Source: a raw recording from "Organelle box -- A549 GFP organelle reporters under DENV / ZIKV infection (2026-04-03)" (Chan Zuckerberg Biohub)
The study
Live A549 human lung adenocarcinoma cells, each well carrying one GFP-tagged organelle marker, were imaged in 3D every 6 h on a spinning-disk confocal, either uninfected (two wells) or infected with dengue or Zika virus.

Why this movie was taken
It is one field of the Zika well D1, one of 9 Zika fields with this marker; 8 dengue and 18 uninfected fields were also filmed. It was not chosen for what it shows. Left panel: GFP-tagged LAMP1, a lysosome marker, as a maximum projection that may not span the cells' whole depth (gamma 0.7, fixed contrast, brightest parts can saturate). Right panel: label-free phase, one plane, same field. There are 4 frames, at 0, 6, 12 and 18 h after the first; filming began a few hours after virus was added, exact delay and dose not given. Scale 0.352 µm per pixel. No channel reports which cells are infected. Cells can move, divide or detach unseen between frames; bleaching, drift and focus are uncorrected. Fields of one well may overlap and are not independent replicates.

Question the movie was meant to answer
Do the LAMP1 signal and the cells' form change over 18 h in a Zika-infected well, and how does this compare with uninfected and dengue wells?

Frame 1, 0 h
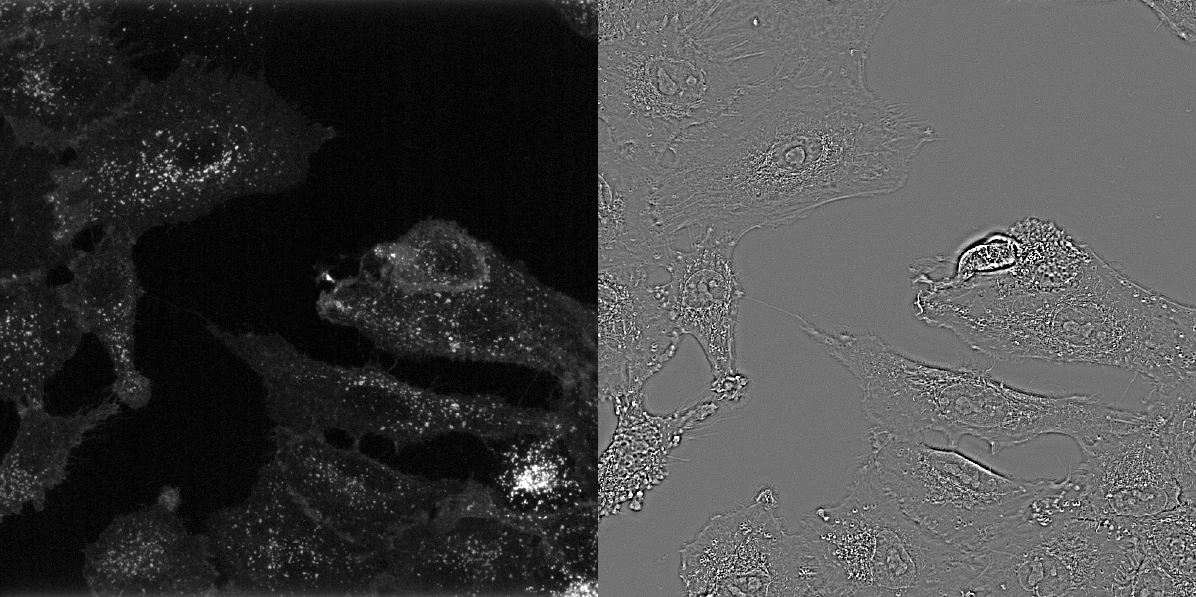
These A549 lung epithelial cells carry GFP on LAMP1, a membrane glycoprotein of late endosomes and lysosomes, the acidic compartments that digest endocytosed and autophagic cargo. Motors move lysosomes along microtubules, inward toward the centrosome or outward toward the edge. From other work, Zika virus enters by endocytosis, fuses with endosomal membrane when the lumen acidifies, then replicates on remodelled ER; infection can alter autophagy and produce large ER-derived vacuoles [PMC6971992, PMC6321027]. The experiment asks whether lysosomes and cell form change as infection proceeds.

At this first time point, hours after virus was added, most cells are still spread and attached, with intact nuclei and nucleoli in phase and thin processes reaching into open substrate; one process ends in a fine strand that already links an elongated cell to a neighbour across a gap. Their lysosomes are discrete puncta, gathered around the nucleus in the large upper cell and more dispersed in others. The faint LAMP1 haze outlining cells probably reflects protein at the plasma membrane and in transit. One cell holds a dense, saturated lysosome cluster, perhaps from higher reporter expression or lysosome accumulation. A few cells have already pulled in: a beaded, granular one at the left, and a compact granular one with a LAMP1-bright rim in the right-hand group, touching a refractile body that may be a rounded or dying cell. Similar beaded cells occur in uninfected wells of this experiment, so this form alone does not report Zika or even stress.

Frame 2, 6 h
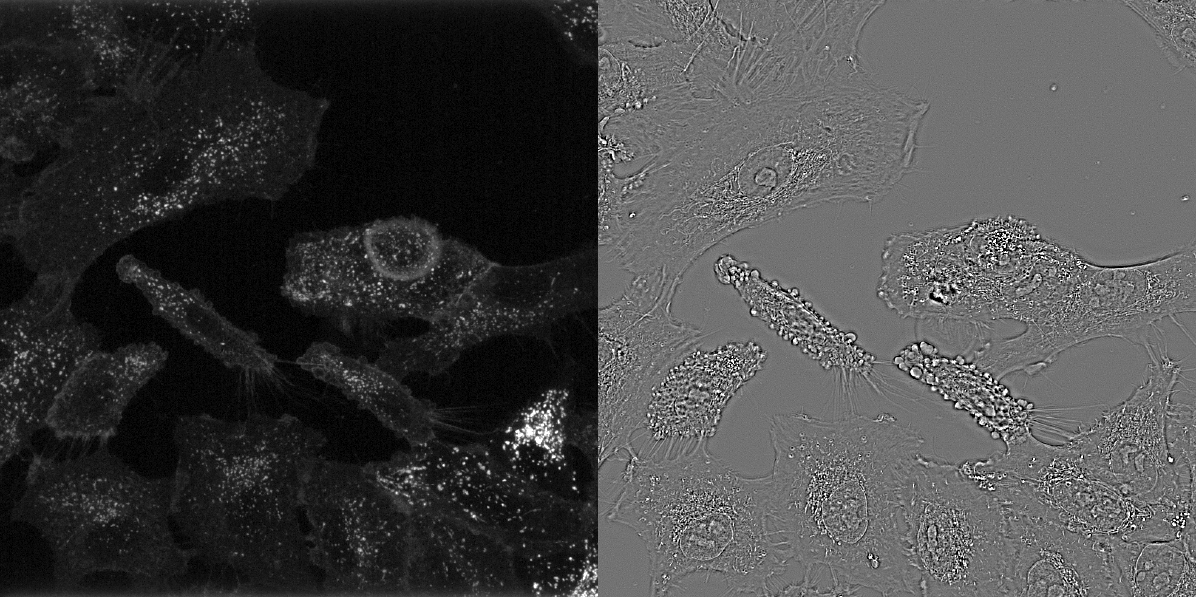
Several cells lose their spread form over these 6 h while their neighbours stay flat. Two are now narrow spindles, roughly 60–70 µm long, and a compact granular cell at the left is probably the beaded one from 0 h, displaced. Their knobbly edges are rounded membrane blebs a few µm wide, some outlined by LAMP1 haze, as expected when a contracting actomyosin cortex drives membrane outward. The thin strands at their margins look like retraction fibres, left where membrane still clings to former adhesions; in other cells these form both at mitotic rounding and when interphase cells lose adhesion [PMC10165398]. The spindles lie end to end, joined by a fine strand, and could be daughters of the elongated cell no longer seen spread there. But that cell was already linked by a strand to a separate neighbour at 0 h, so two linked cells may simply have contracted. Early cytopathic injury is possible, though uninfected wells hold similar blebbing cells.

Lysosomes remain discrete puncta, crowded to one side of the nucleus in each spindle, though LAMP1 marks their membrane and cannot report leakage. The large upper cell stays spread, its nucleus slightly further from the free edge and its lysosomes in a band ahead of it. The brightest cluster persists, and a neighbouring cell holds large, bright puncta, some in rows suggesting microtubule tracks; that cell may have moved in. The refractile body has mostly gone, leaving a small clump. The LAMP1-rimmed cell that adjoined it is now a rounder profile about 25 µm across containing its own puncta, so it is probably a whole cell lying on, or engulfed by, its neighbour.

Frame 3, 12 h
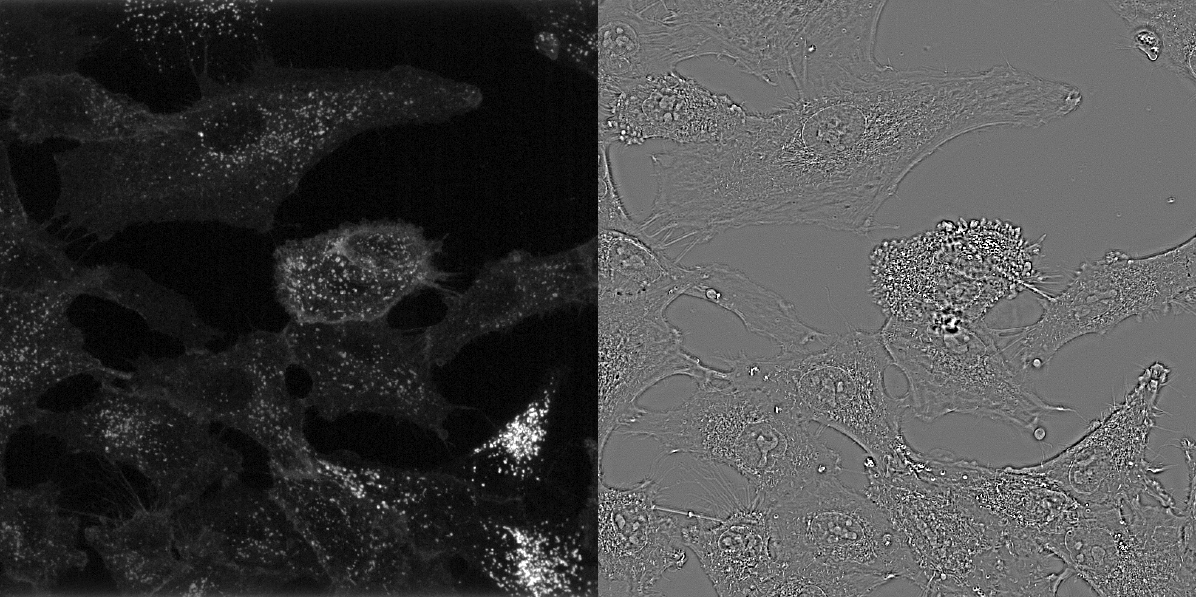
The contraction seen at 6 h was probably reversible: both spindles and the compact left-hand cell are gone, and thin, spread cells with scattered lysosomes and new neighbour contacts occupy their place. If these are the same cells, they rebuilt adhesions and flattened, which weakens the injury reading and fits migration or recovery after division. With 6 h gaps, cell replacement remains possible.

Meanwhile other cells contract. An upper-left cell has become granular and beaded, and the cell carrying the round profile has pulled in with it to form one blebbing mass about 55 by 40 µm, leaving retraction fibres toward its right-hand neighbour. Its stronger LAMP1 haze probably reflects thicker cytoplasm and folded surface membrane, not necessarily more LAMP1. The round profile is now a less distinct oval still containing puncta, so engulfment remains unproven. Detachment, preparation for mitosis or infection could each explain this contraction.

The large upper cell has narrowed and tapers into open substrate, and its nucleus has moved roughly 25 µm toward that end, so the whole cell is probably polarized and migrating, with lysosomes beside its nucleus and along the extension. The brightest lysosome cluster still reaches into its cell's pointed process, consistent with microtubule transport. A second bright cell is now more fully in view at the lower edge, so local brightness partly reflects movement.

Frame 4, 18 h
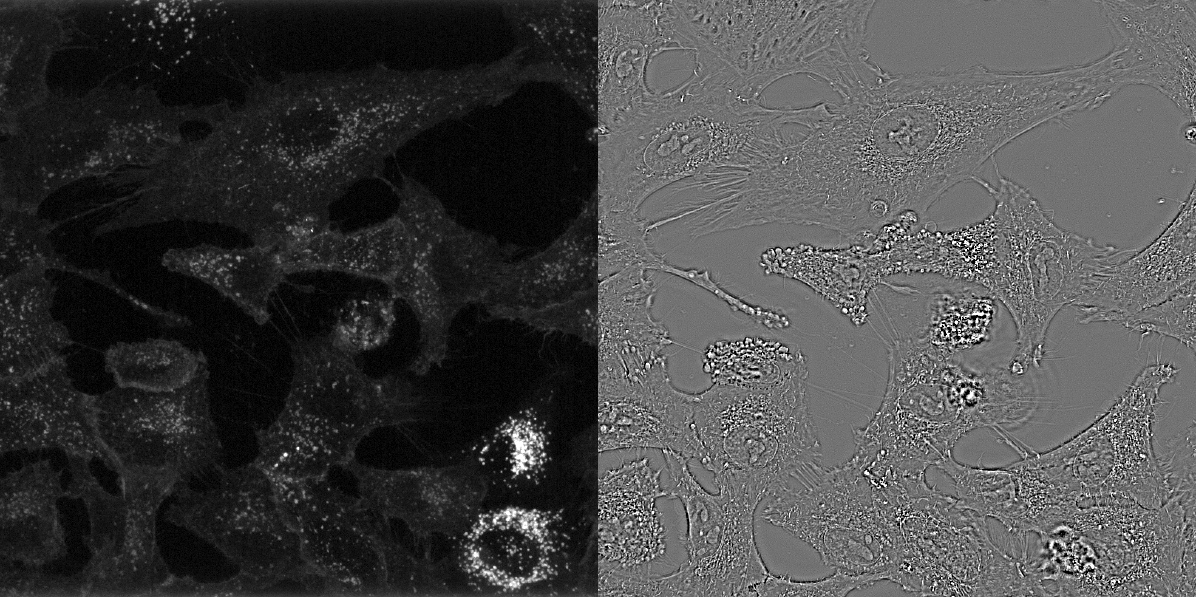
Another set of cells is now contracted, but lysosomes across the field remain discrete puncta, with no general LAMP1 gain or collapse. Cells have also closed much of the gap: they cover about 80% of the field, against 60–65% at the start, so net loss of the layer is not seen. At least three compact, granular bodies lie among spread cells, and a left-hand process has narrowed to a knobbly strand. The left-hand body shows a LAMP1-bright rim and lies against a spread neighbour, as the profile of 6 h did; a rounded cell's folded surface membrane would give this without engulfment. The small central body has coarse, clumped LAMP1 signal, perhaps lysosomes crowded by rounding; mitosis, early death or infection could each explain it.

The cell compacted at 12 h is no longer recognisable. Elongated granular cells occupy its place, so it may have partly respread or divided, but the 6 h gap hides which. The granular upper-left cell seems to have flattened, again suggesting that contraction can reverse.

The large upper cell's nucleus has advanced another 25 µm or so toward its extended end, which now reaches other cells, while strands trail behind: this supports migration. In the lower bright cell, lysosomes ring a dark centre about 20 µm wide, the size of the nucleus seen beside them at 12 h, and phase shows a nucleus-like outline there, so a vacuole is less likely. A coarse clump, perhaps debris, overlaps one edge. Compact, blebbing cells also occur in uninfected wells, so none of this can be attributed to Zika.

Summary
A549 cells keep their lysosomes as separate compartments that motors position along microtubules, while actomyosin and adhesions set cell form. At 0 h most cells are spread, with LAMP1 puncta perinuclear or dispersed. By 6 h two cells are blebbing spindles with probable retraction fibres and a left-hand cell is compact; at 12 h flat cells fill their place, so this contraction was probably reversible. A compact cell with a LAMP1-bright rim, present from 0 h, is a round profile on or in its neighbour at 6 h; the pair has contracted at 12 h and is not recognisable at 18 h, when at least three other compact granular bodies are present. The large upper cell tapers by 12 h and moves its nucleus about 25 µm toward that end in each of the last two intervals, trailing strands, which fits polarized migration. Cells close much of the open substrate, from 60–65% to about 80% cover. Lysosomes remain punctate throughout. One persistently bright cell changes the shape of its cluster, and a second has lysosomes ringing a nucleus-sized dark centre at 18 h.

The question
Partly. Cell form changes clearly: spindles at 6 h, a contracted pair at 12 h, and several compact bodies at 18 h, although some contraction appears to reverse. LAMP1 haze is steady and there is no collapse into one pattern; distinct puncta per cell area fall by roughly a fifth, modestly, and focus, bleaching or spreading could cause that. The brightest clusters saturate. In three uninfected fields viewed for comparison, cells also close gaps, compact blebbing cells come and go, and the brightest puncta become fewer; one dengue field keeps a similar haze and also loses its brightest puncta, and a second Zika field brightens slightly. So nothing here stands out as a Zika effect, though so few fields from one well per virus cannot exclude one. With no infection marker and no pre-infection frame, neither the changes nor the apparent stability can be assigned to Zika.

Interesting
1. Contraction may be a cycle rather than one-way injury: spindles at 6 h give way to spread cells at 12 h. They could be daughters of one cell, or two neighbours already linked by a strand at 0 h. Moderately sure of the shape changes, unsure that the same cells respread. Imaging every 5–10 min with a nuclear label and a death dye, in infected and control wells, would test this.

2. A LAMP1-rimmed compact cell beside a refractile body at 0 h is a round profile, about 25 µm across with its own puncta, on or in a neighbour at 6 h, and less distinct at 12 h. Another rimmed body appears at 18 h. Overlying rounded cells are the simplest reading; cell-in-cell engulfment is possible. Low confidence. The 3D stacks, a membrane label and an acidity dye would separate these.

3. Two cells carry far more LAMP1 signal than their neighbours, and one forms a lysosome ring at 18 h, probably around its nucleus. Equally bright cells occur in an uninfected field and a dengue field, which favours uneven reporter expression over a Zika effect. Sure of the brightness difference, unsure of the cause. Staining endogenous LAMP1, DNA and Zika envelope protein after the last frame would test this.

